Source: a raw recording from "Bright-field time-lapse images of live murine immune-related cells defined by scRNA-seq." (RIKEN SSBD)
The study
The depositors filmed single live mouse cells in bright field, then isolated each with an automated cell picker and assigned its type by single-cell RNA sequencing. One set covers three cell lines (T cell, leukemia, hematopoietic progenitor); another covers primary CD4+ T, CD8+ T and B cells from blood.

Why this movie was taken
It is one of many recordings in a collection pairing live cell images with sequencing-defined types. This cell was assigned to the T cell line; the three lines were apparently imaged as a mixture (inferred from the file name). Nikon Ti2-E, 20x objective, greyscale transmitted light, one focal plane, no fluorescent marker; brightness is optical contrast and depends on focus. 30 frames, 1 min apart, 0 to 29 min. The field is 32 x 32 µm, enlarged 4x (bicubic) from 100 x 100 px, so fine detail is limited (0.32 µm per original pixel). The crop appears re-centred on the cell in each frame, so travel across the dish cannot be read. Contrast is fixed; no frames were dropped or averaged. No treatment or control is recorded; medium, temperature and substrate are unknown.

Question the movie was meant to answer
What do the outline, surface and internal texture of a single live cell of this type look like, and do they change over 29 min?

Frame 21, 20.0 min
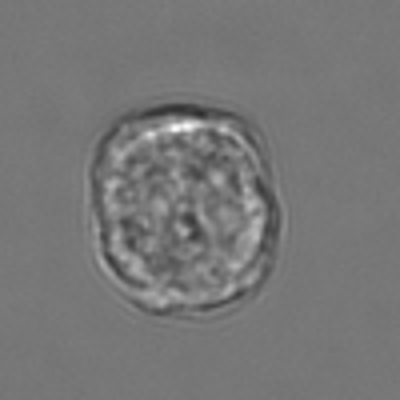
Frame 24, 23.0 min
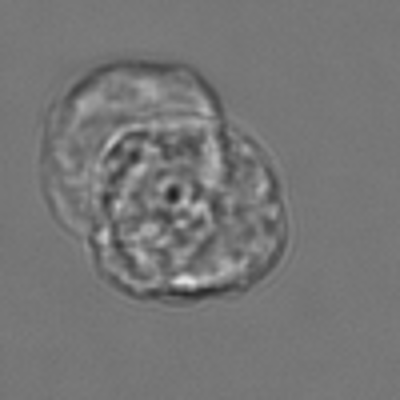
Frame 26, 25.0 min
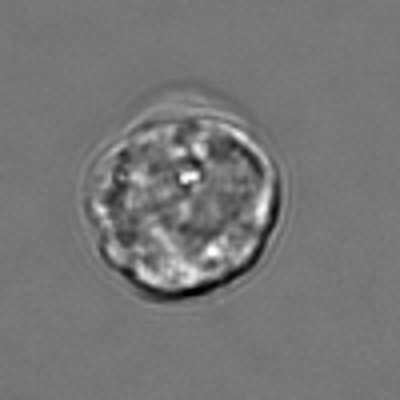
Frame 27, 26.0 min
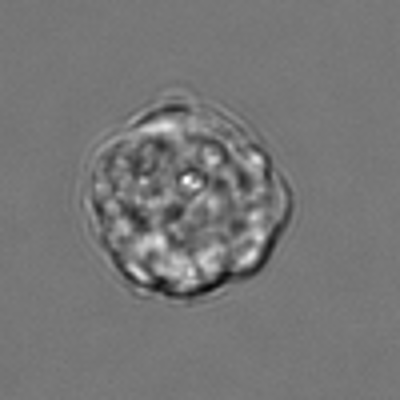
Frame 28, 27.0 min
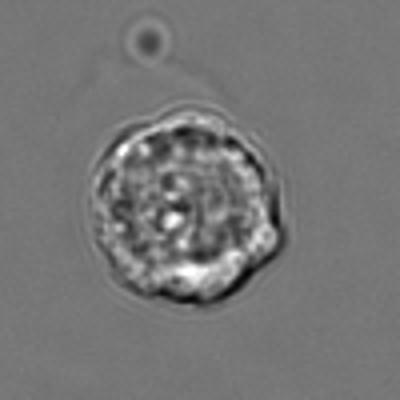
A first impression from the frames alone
A broad, organelle-poor lobe separates from the granular body over about three minutes, then withdraws or is lost from view within two. Seen: a cap at 21 min becomes a lobe reaching about 5 µm beyond the granular body at 23 min. It is a veil at 24 min and a low cap at 25 min. This is slower and far larger than the one-minute lobes elsewhere in the movie, and the traced projected area rises by about a third. Known: lymphocytes can extend thin lamellae or large blebs, and bleb growth usually takes tens of seconds. Inference: one cell may have briefly spread a lamella or giant bleb and then pulled it in. The absence of any persistent second granular body afterwards mildly favours one cell, but focus shifted at 24 min.

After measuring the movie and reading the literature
A round T-line cell briefly shows a broad lobe
In one film of one nearly round mouse T-line cell, a wide pale lobe appears beyond the edge by about a third of the body width over three minutes and then fades; it is most likely a large version of the thin sheets white blood cells are known to make, but a second cell slipping past has not been ruled out.

What could not be tested comes first. No marker, full field, z-stack or faster sampling exists here, and my pixel search for a hidden second cell failed its own control: it found only 7 of 30 synthetic overlays, so its negative result does not count.

What is seen is one event in one cell. For its first twenty minutes this mouse T-line cell is a nearly round body about 16 um across, with a restless edge and occasional narrow pale crescents. Between 20 and 23 minutes a pale lobe grows from its upper-left flank, reaching 2.4, 4.2, 4.6 and then 5.4 um beyond a circle fitted to the rest of the body. Traced area rises from 223 to 289 um2, or 1.33 times the movie median; no earlier frame exceeds 1.08. The peak survives every threshold and no splice shows. The observation is confirmed.

Two parts of the description need care. The lobe is smoother than the uncovered body from frame 23, but not in frame 22, and never blank. The 'veil' at 24 minutes is largely a focus change: reach is still 5.0 um, falling to 1.6 um a minute later.

I favour a broad sheet-like protrusion, mostly withdrawn (about 58%). The body keeps its diameter, only one body is left, the lobe shrinks on the flank it grew from, and its margin can be followed across the body. Both rims are visible together, which two stacked round cells should not allow; that is inference.

A second cell or ghost remains possible (about 21%). The arc is as wide as a cell, the lobe rim is blurrier than the body's, and synthetic overlays reproduce the lobe's texture ratio. Because this is a single-plane projection through a moving crop, overlap of two objects could produce the same picture. No averaging or dropped frames are recorded. A giant bleb is less likely (about 18%): published T-cell blebs are about 3 um wide and last under a minute.

None of five other movies, all frames viewed, shows such a lobe beside a round body. One of three other T-line cells makes smaller crescents; the one leukemia cell, polarised throughout, shows pale veils.

The record does not mention protrusions, and no paper was found. The nearest work I opened, PMC5614560, shows free-standing sheets on HL-60 cells lasting about 60 seconds, and planar protrusions on Jurkat T cells. What is left as new is one longer-seeming example, which one frame a minute cannot separate from several short ones.

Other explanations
1. A second cell, flattened or dying, or a ghost, sliding past or out from beneath: about 21%. For: cell-wide arc, blurrier rim, changed focus, mixed culture, moving crop, texture ratio compatible with two-cell overlays. Against: no second body before or after; unchanged body size; reach shrinks on the same flank instead of moving outward; both rims visible together. Hidden-rim search: none of 3 frames beyond null (p 0.30, 0.98, 0.83), but the same test found only 7 of 30 synthetic overlays at full strength, 4 of 30 at 0.7 and 1 of 30 at 0.4, so this null result does not count.
2. Giant bleb or pressure-driven lobe of the same cell: about 18%. For: rounded, smooth-rimmed. Against: blebs in Arp3-depleted T cells expand in about 19 s, retract in about 32 s, are about 3 um wide, about 2% of cell area, and were absent from control cells. One-minute sampling could merge successive lobes, blebs or sheets.
3. Crop switch, splice or focus artefact alone: about 3%. Frame differences 7.2-8.8 grey in frames 21-27 against 6.9-10.0 in the rest. Focus affects fading but is unlikely to add 79 um2 on one flank.

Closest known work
Nearest, PMC5614560 (opened; passages only): HL-60 neutrophil-like cells make free-standing lamellar sheets 0.5-0.8 um thick, most projecting into the medium without touching glass, lasting about 60 s; similar planar protrusions by SEM on fixed Jurkat T cells. Same: broad sheet-like protrusion on a leukocyte. Differs: crawling, stimulated cells, 3D fluorescence, shorter life. Left as new: at most one unmarked, 4-5 min example on a round mouse T-line cell.
PMC7028084 (opened; passages only): control T cells show lamellipodia, Arp3-depleted ones blebs about 3 um wide with expansion 19 s and retraction 32 s. Same: bright-field T-cell protrusions. Differs: blebs much smaller and faster.
PMC2808253 (not opened, abstract): T cells on nocodazole bleb instead of keeping a lamellipodium.
PMC13064307 (not opened, abstract): coronin-null Dictyostelium have a large hyaline front zone; similar look, different organism.

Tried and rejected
Splice or duplicate frame: no jump. Threshold effect: peak survives six thresholds. Noise: lobe far exceeds blank field. Hidden rim of a second cell: nothing beyond null, but a positive control of 30 synthetic overlays was found only 7 times, so not evidence. Texture as proof of a sheet: rejected, overlays span the observed ratios and frame 22 goes the other way. Overlap/body texture ratios (1.28, 0.98, 1.11) are equally undecided; frame 23 falls below the full-strength overlay range (1.06-1.81) but within the weaker ones. Inscribed-circle reach: unreliable where particles or veils join the mask. The frame-28 arc as a continuation of the lobe: undecided. Dataset paper: not found.

